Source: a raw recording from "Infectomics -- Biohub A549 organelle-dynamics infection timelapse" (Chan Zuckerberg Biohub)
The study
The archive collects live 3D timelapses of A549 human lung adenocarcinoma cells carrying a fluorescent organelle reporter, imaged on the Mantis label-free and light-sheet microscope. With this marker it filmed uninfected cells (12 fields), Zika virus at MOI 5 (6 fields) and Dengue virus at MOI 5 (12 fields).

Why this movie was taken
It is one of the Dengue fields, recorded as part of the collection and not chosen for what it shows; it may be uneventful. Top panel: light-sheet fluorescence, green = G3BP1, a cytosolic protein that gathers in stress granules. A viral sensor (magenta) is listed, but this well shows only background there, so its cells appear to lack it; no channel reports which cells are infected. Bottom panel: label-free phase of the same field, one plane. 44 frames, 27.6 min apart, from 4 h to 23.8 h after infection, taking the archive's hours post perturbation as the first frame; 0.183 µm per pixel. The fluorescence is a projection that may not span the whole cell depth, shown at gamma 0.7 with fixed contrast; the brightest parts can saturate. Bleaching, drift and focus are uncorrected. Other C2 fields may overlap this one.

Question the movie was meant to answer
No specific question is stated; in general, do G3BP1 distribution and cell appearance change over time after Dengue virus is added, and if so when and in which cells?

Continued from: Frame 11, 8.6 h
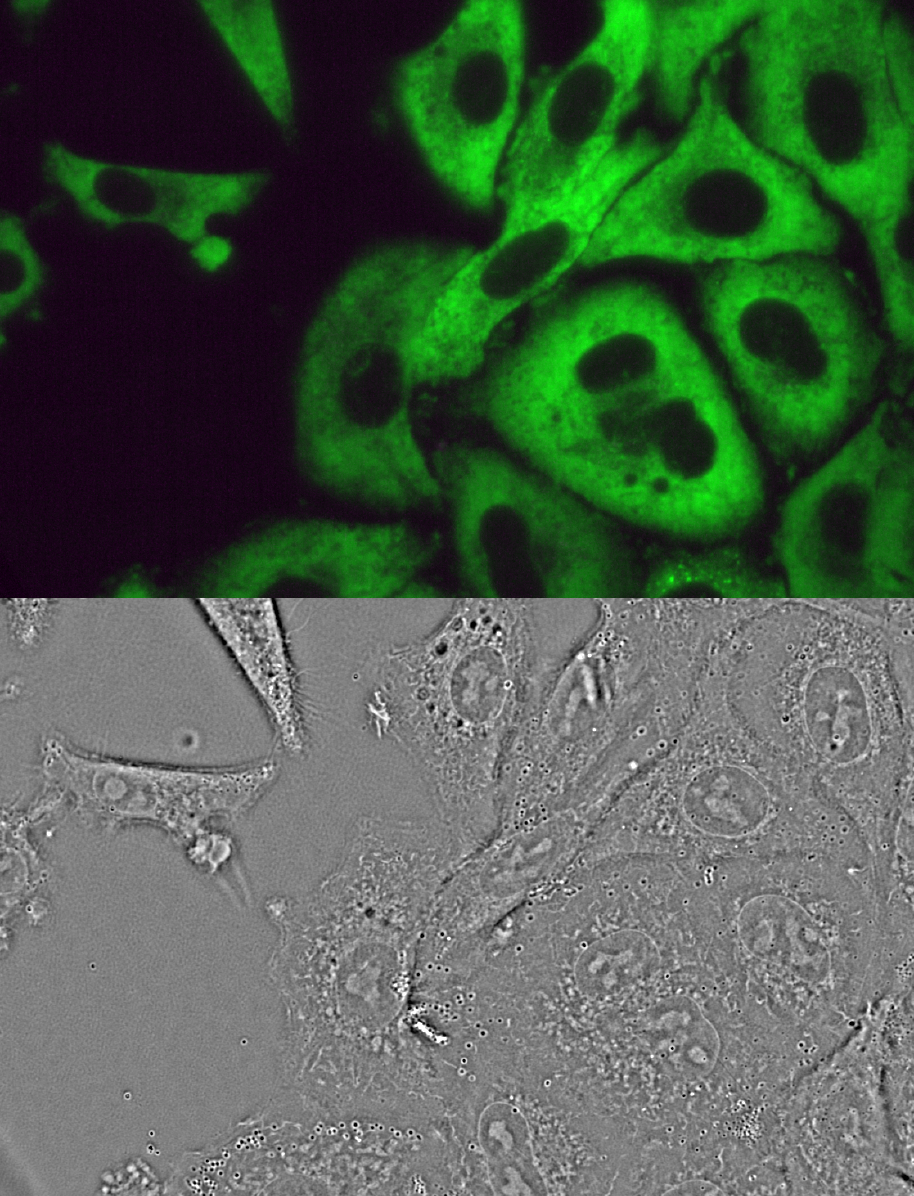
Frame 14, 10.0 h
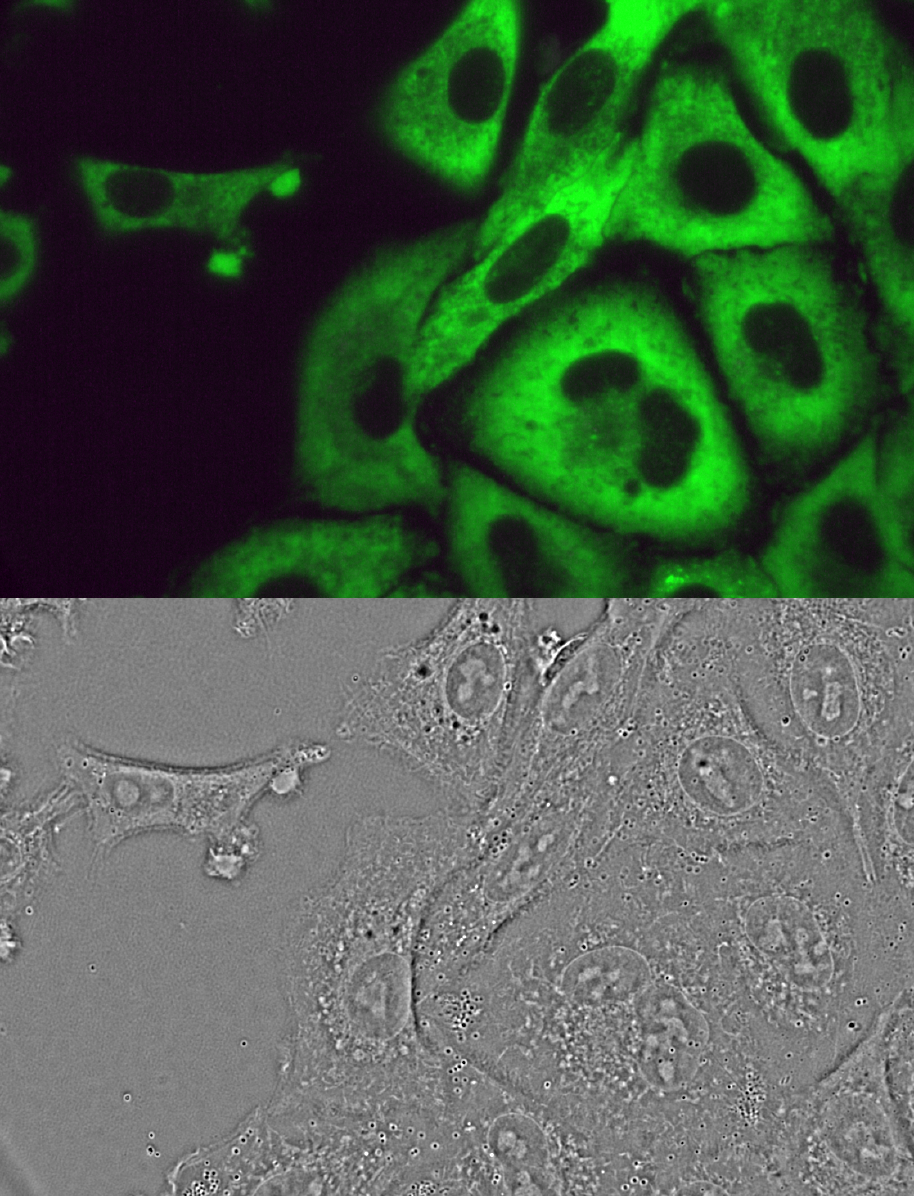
The granule-bearing cell is remodelling its stress response. Its many fine G3BP1 puncta brightened and coarsened through 9.5 h, as condensates do when they fuse. By 10.0 h the brightest bodies are clustered at one side of the nucleus, with only fine puncta elsewhere, and more of its visible cytosol looks diffuse. Partial disassembly as translation restarts would fit, as would granules moving out of view, since most of this cell is hidden. Its neighbours did not follow, so the response has not spread.

The binucleate cell has drawn its two nuclei together, their concave faces around a granular, G3BP1-poor organelle zone. They are probably gathering around a shared centrosome-Golgi region. The paired small voids touch at 9.1 h and look like one by 9.5 h; fusing vacuoles or simple overlap would both do this. A few faint specks in the organelle zone fall short of stress granules.

The upper edge-cell daughter pushed a long process toward the cluster, then partly withdrew it into a thick bulb, still probing rather than settling. The tapered cell in the gap retreated out of view by 9.1 h.

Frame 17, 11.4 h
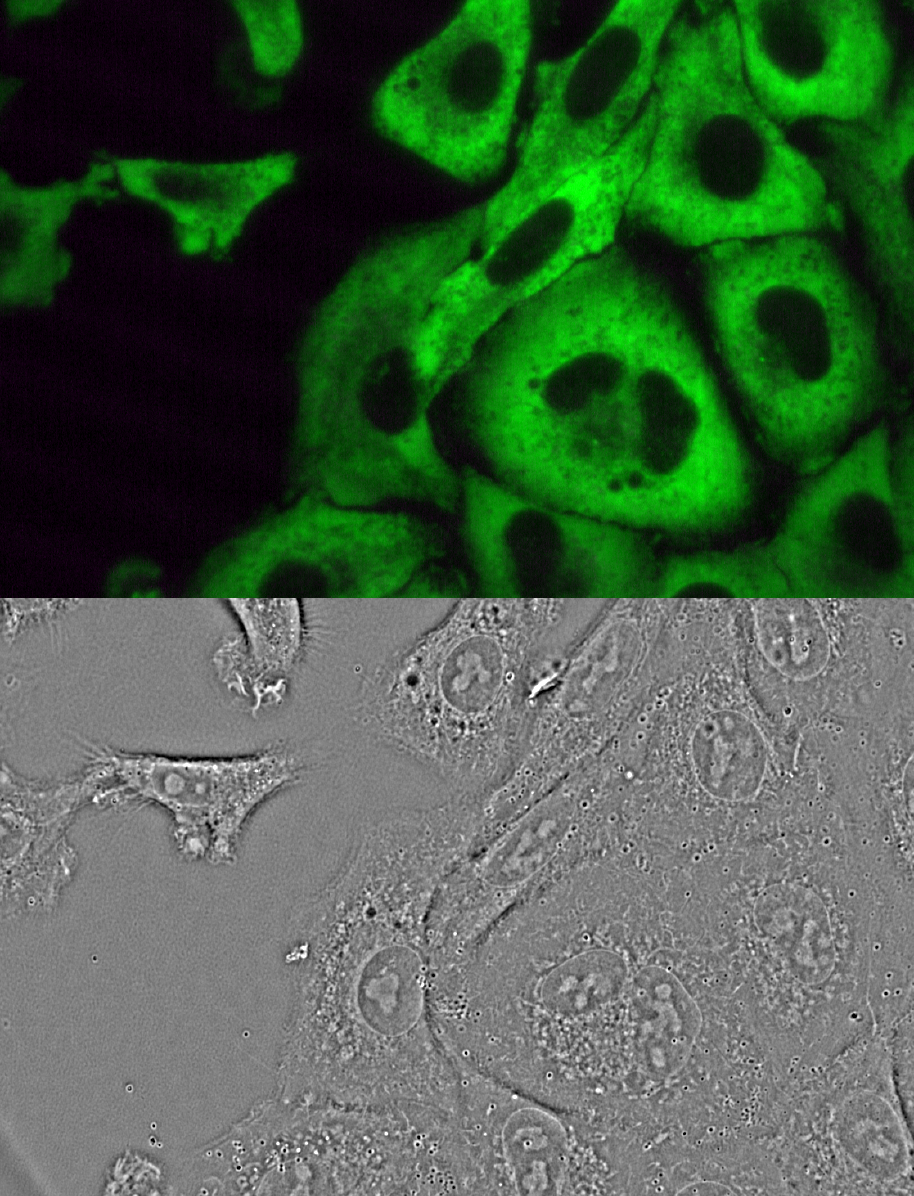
The lone stress response has resolved, and quickly. The cell below the binucleate one still held bright G3BP1 bodies at 10.0 h, but by 10.4 h the same visible rim of cytosol around its nucleus is smooth, and it stays smooth as more of the cell comes into view by 11.4 h. Clearance within 28 minutes fits disassembly as translation restarts better than granules moving out of sight, though most of the cell is still hidden. The whole visible episode lasted under two and a half hours. No neighbour has formed convincing granules.

The binucleate cell's paired small voids are distinct again from 10.4 h and have drawn apart by 11.4 h, so they had overlapped rather than fused. A third has sharpened beside the upper nucleus. Such persistent, unfused bodies keep micronuclei plausible, though vacuoles remain possible. The two nuclei still curve around the organelle zone, whose few specks have not grown.

The upper edge-cell daughter shot out a thin, bulb-tipped process by 10.9 h, then withdrew it into a thicker, triangular body while contacting the neighbour behind it, probably its sister. Another cell has crawled into the gap behind a ruffled front.

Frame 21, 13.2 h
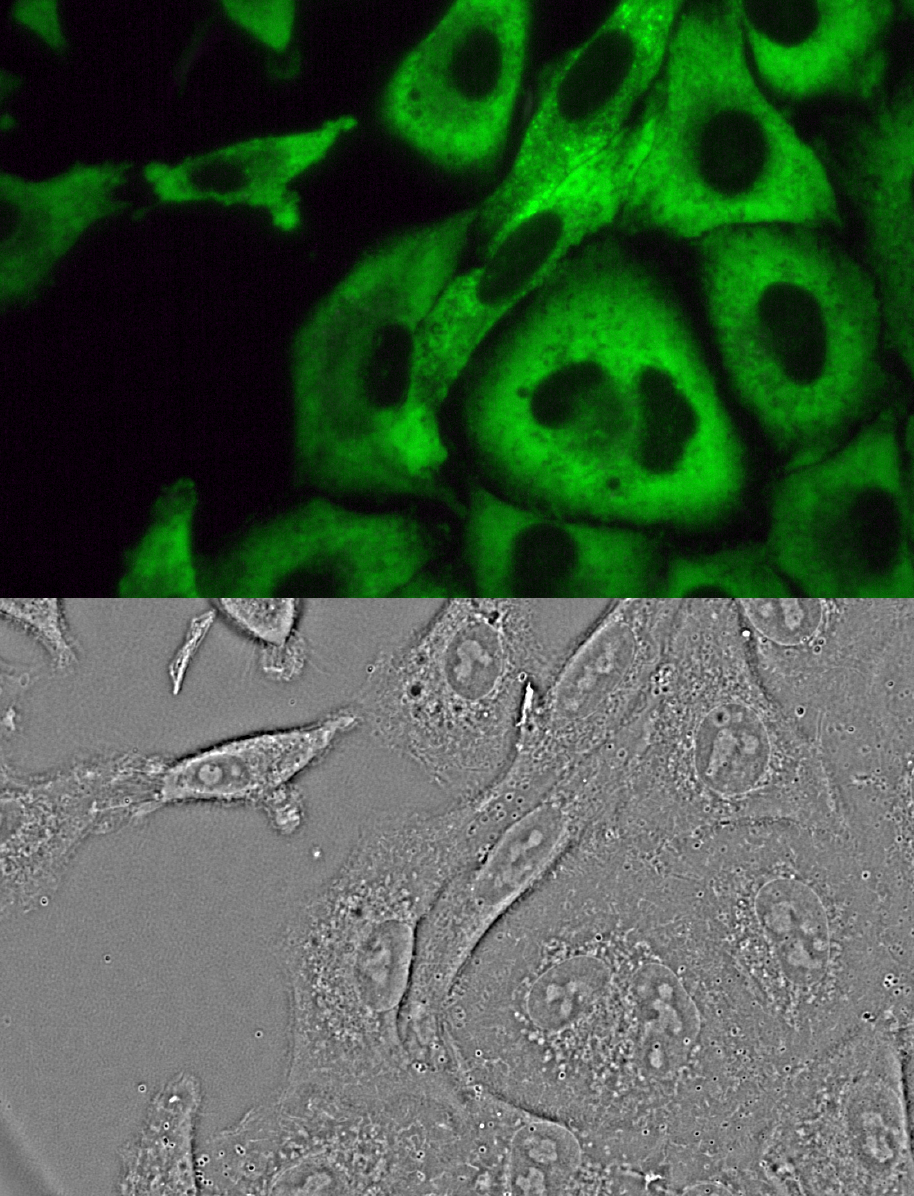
A second cell may now be starting a G3BP1 stress response. The upper of the two elongated cells wedged through the cluster gains fine puncta in its cytosol, faint by 11.8-12.3 h and more numerous by 13.2 h, while most neighbours stay smooth. Small, slowly emerging assemblies would fit a modest, partial block in translation initiation. They remain finer than the first responder's granules, and thin, overlapping cytoplasm could add texture, so this is provisional. Whether dengue is responsible cannot be told.

The lower elongated cell is pushing between the flat edge cell and the binucleate cell. Its G3BP1-rich end advances past the edge cell's nucleus and fans out, while that nucleus narrows, probably squeezed by the intruder.

The upper edge-cell daughter is still probing: it streamlined into a spindle, sent a thin process toward the cluster at 12.7 h, then shortened it again.

In the binucleate cell, only one of the paired voids remains visible, which again leaves vacuole versus micronucleus open.

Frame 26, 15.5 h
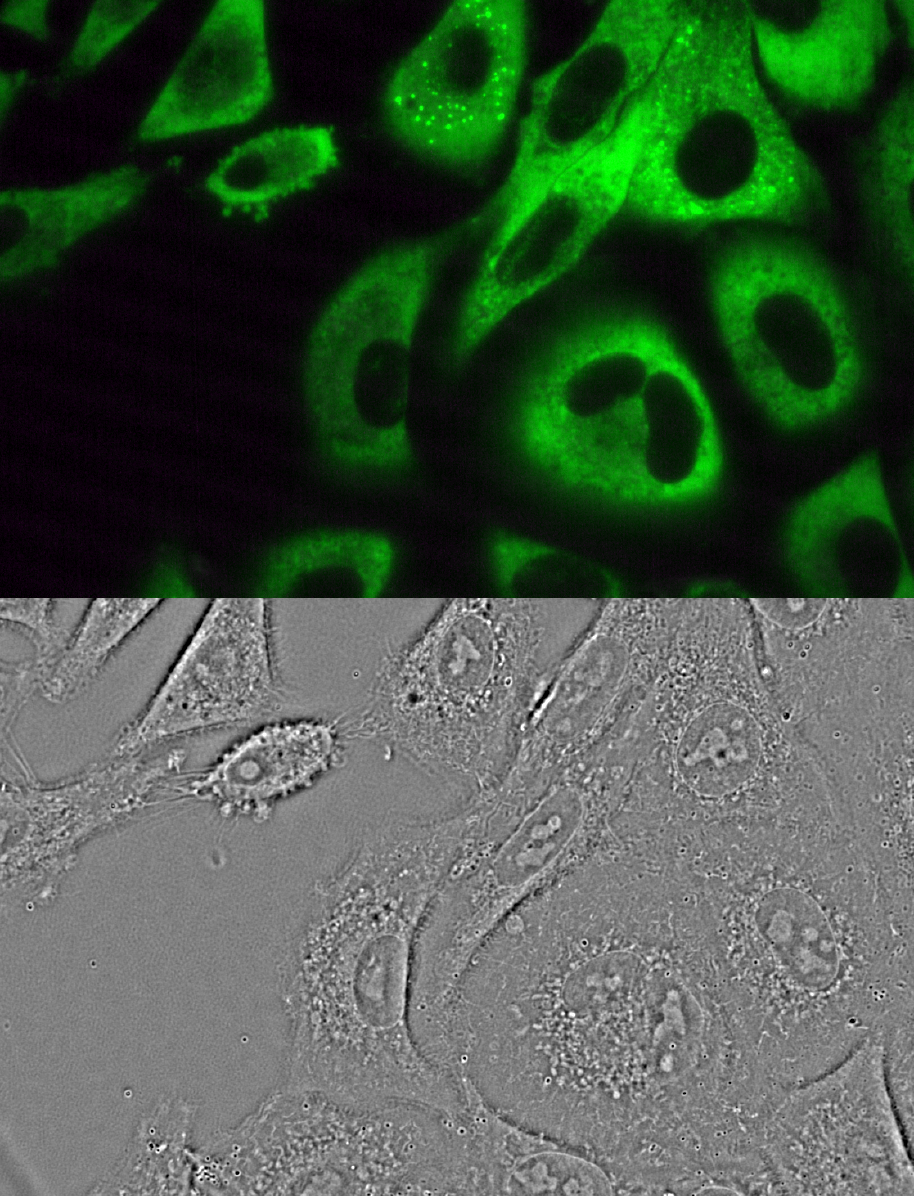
Stress-granule assembly is now recurring in separate cells. The vacuolated cell at the cluster's open edge, smooth at 13.7 h, is filled with many fine G3BP1 puncta by 14.1 h; by 15.5 h they are larger, brighter and round, as expected if condensates nucleate and then grow and fuse. The triangular cell beyond the two elongated cells follows by 15.1 h with finer puncta. Staggered onset in cells that are not direct neighbours suggests each crosses its own threshold for translational arrest. Accumulating dengue RNA activating PKR is plausible, but infection remains unreported. The upper elongated cell, the provisional second responder, is smoother again, so its fine puncta were short-lived.

The lower elongated cell has stopped advancing: its thick, fanned tip is gone by 13.7 h, but a thinner end stays wedged against the flat edge cell through 15.1 h. The apparent gap at 15.5 h probably reflects a higher fluorescence plane, which also narrows the binucleate cell's G3BP1 area although its phase outline holds. The upper edge-cell daughter, after more probing, contracts into a knobbly oval by 15.1 h; its intact nucleus argues against mitosis.

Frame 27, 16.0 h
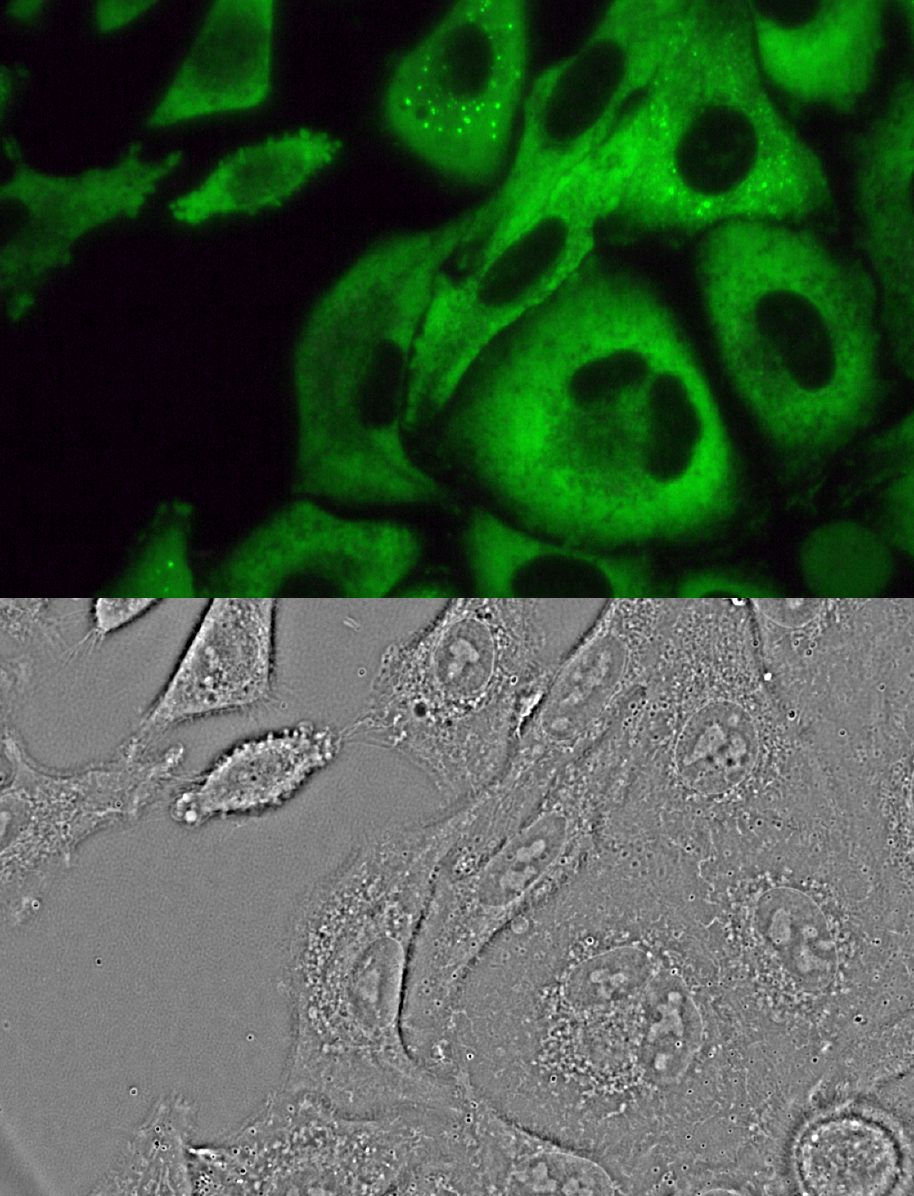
A cell beyond the binucleate one, away from the open space, has rounded up, probably entering mitosis. At 15.5 h it was tapered with a clear nucleus; now it is a smooth sphere with a strong phase rim and G3BP1 spread evenly, without a nuclear void. Nuclear-envelope breakdown would explain this, but the fluorescence plane now looks lower and could miss a nucleus, and death remains possible until it divides or fragments.

Both granule-bearing cells sustain their stress response. In the vacuolated cell, G3BP1 gathers into fewer, larger puncta, and the triangular cell's stand out more sharply, as expected if condensates grow and fuse, although the focal change also affects which granules are seen.

The binucleate cell's G3BP1 area has widened again, supporting a focal cause for its narrowing. The lower elongated cell's G3BP1 likewise reaches the flat edge cell again, because the lower plane now includes its thin, wedged end. The upper edge-cell daughter has stretched into a spindle again.

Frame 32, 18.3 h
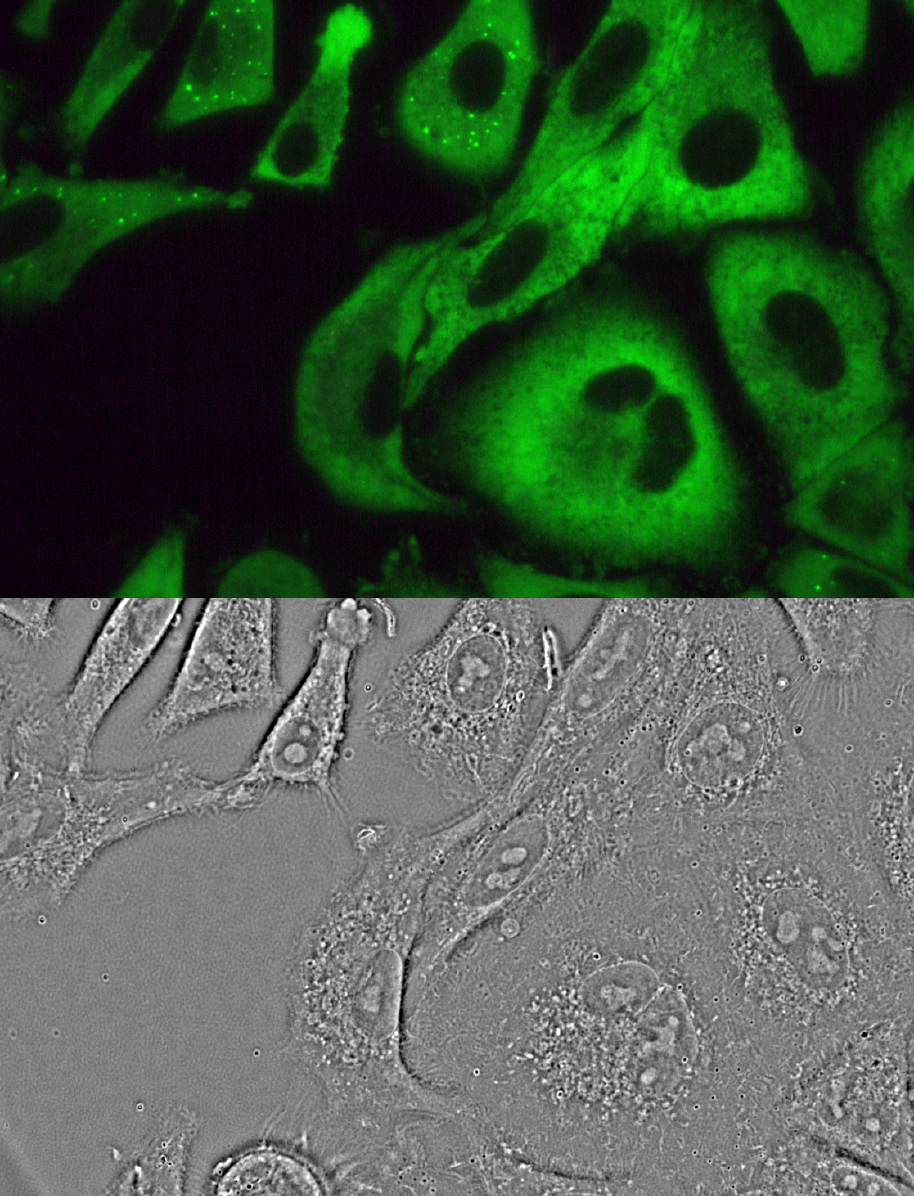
Stress-granule responses are starting and ending independently in different cells. The triangular cell beyond the elongated pair loses its G3BP1 puncta between 16.4 and 17.4 h and stays smooth, probably as granules disassemble and translation restarts, although focus could hide fine ones. The vacuolated cell keeps its granules, but fewer remain by 18.3 h. By 17.8-18.3 h, scattered puncta appear in two previously smooth cells across the open space. Such asynchronous, reversible arrest would fit intermittent eIF2α signalling, but does not identify dengue as its cause.

The rounded cell beyond the binucleate one divided by 16.4 h, confirming mitosis. Its daughters spread with visible nuclei by 16.9 h and carry a few G3BP1 puncta, which are sparser by 18.3 h; this may be brief post-mitotic stress. Below the flat edge cell, another cell has rounded on retraction fibres by 17.8 h, probably entering mitosis.

The upper edge-cell daughter reversed its probing: a blebby bulb toward the cluster at 16.9 h gave way to a long, bulb-tipped process pointing away from the open gap.

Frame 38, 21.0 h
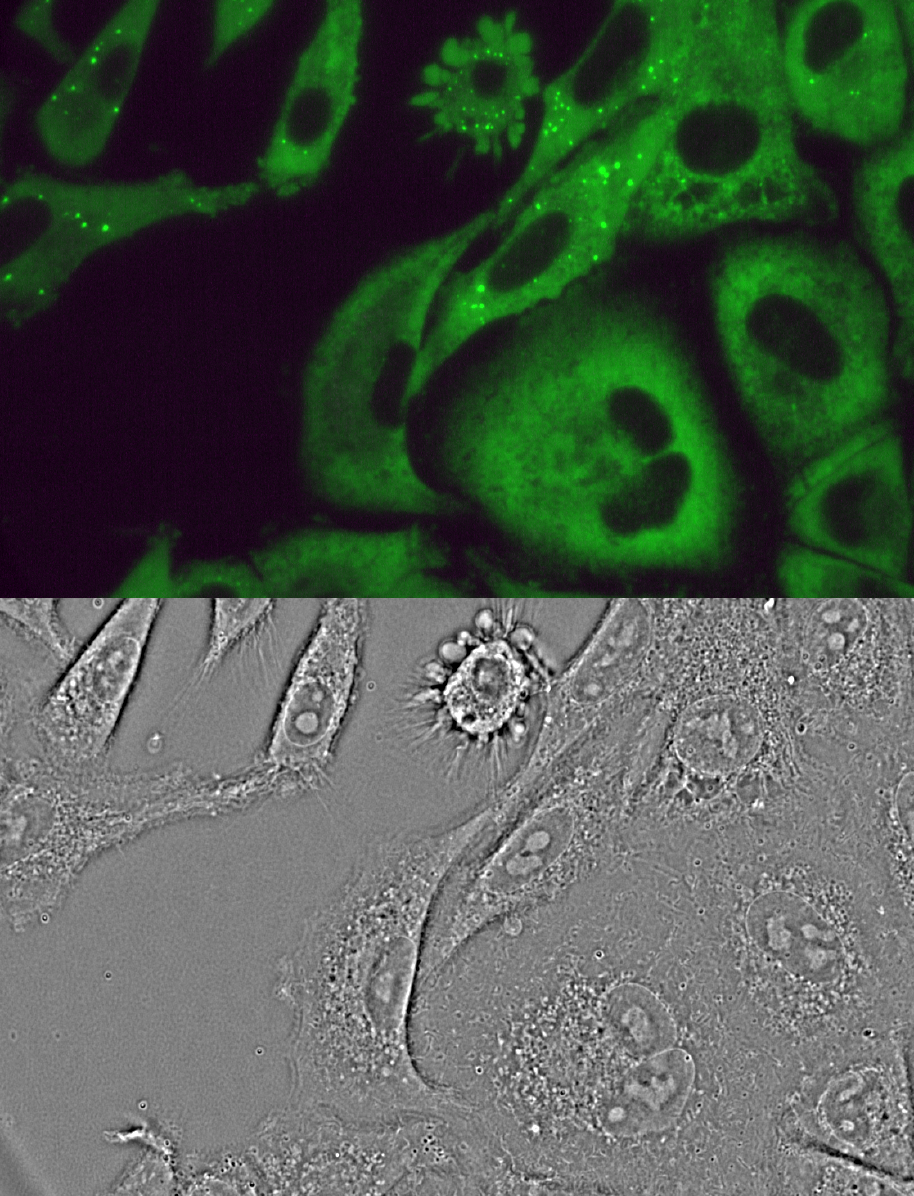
Stress granules now form in several touching cells almost together. By 20.1 h G3BP1 puncta appear within one 28-minute interval in the lower elongated, upper elongated and triangular cells; the triangular cell, smooth since 17.4 h, is responding a second time. The vacuolated cell also cycles: it thins to a few puncta by 18.7 h, then fills with many by 20.6 h. Repeated assembly and clearance would fit eIF2α phosphorylation being reversed and re-triggered, as dengue RNA accumulates or from shared local stress. In the lower elongated cell, granules are fewer and some larger by 21.0 h, as when condensates fuse. The edge-cell daughter carries puncta from 18.7 h. The binucleate and flat edge cells are still smooth.

The vacuolated cell then contracts within 28 minutes into a blebbing sphere at 21.0 h, still holding granules and a nuclear void; actomyosin-driven apoptosis is likely.

Division continues: the cell rounded below the flat edge cell is two by 18.7 h. A cell beyond the triangular one blebs without a nuclear void at 18.7 h, respreads with a nucleus by 19.2 h, probably leaving mitosis, and carries puncta from 19.7 h.

The triangular cell gains G3BP1-excluding vacuoles beside its nucleus by 19.7 h, perhaps dilated ER or endosomes.

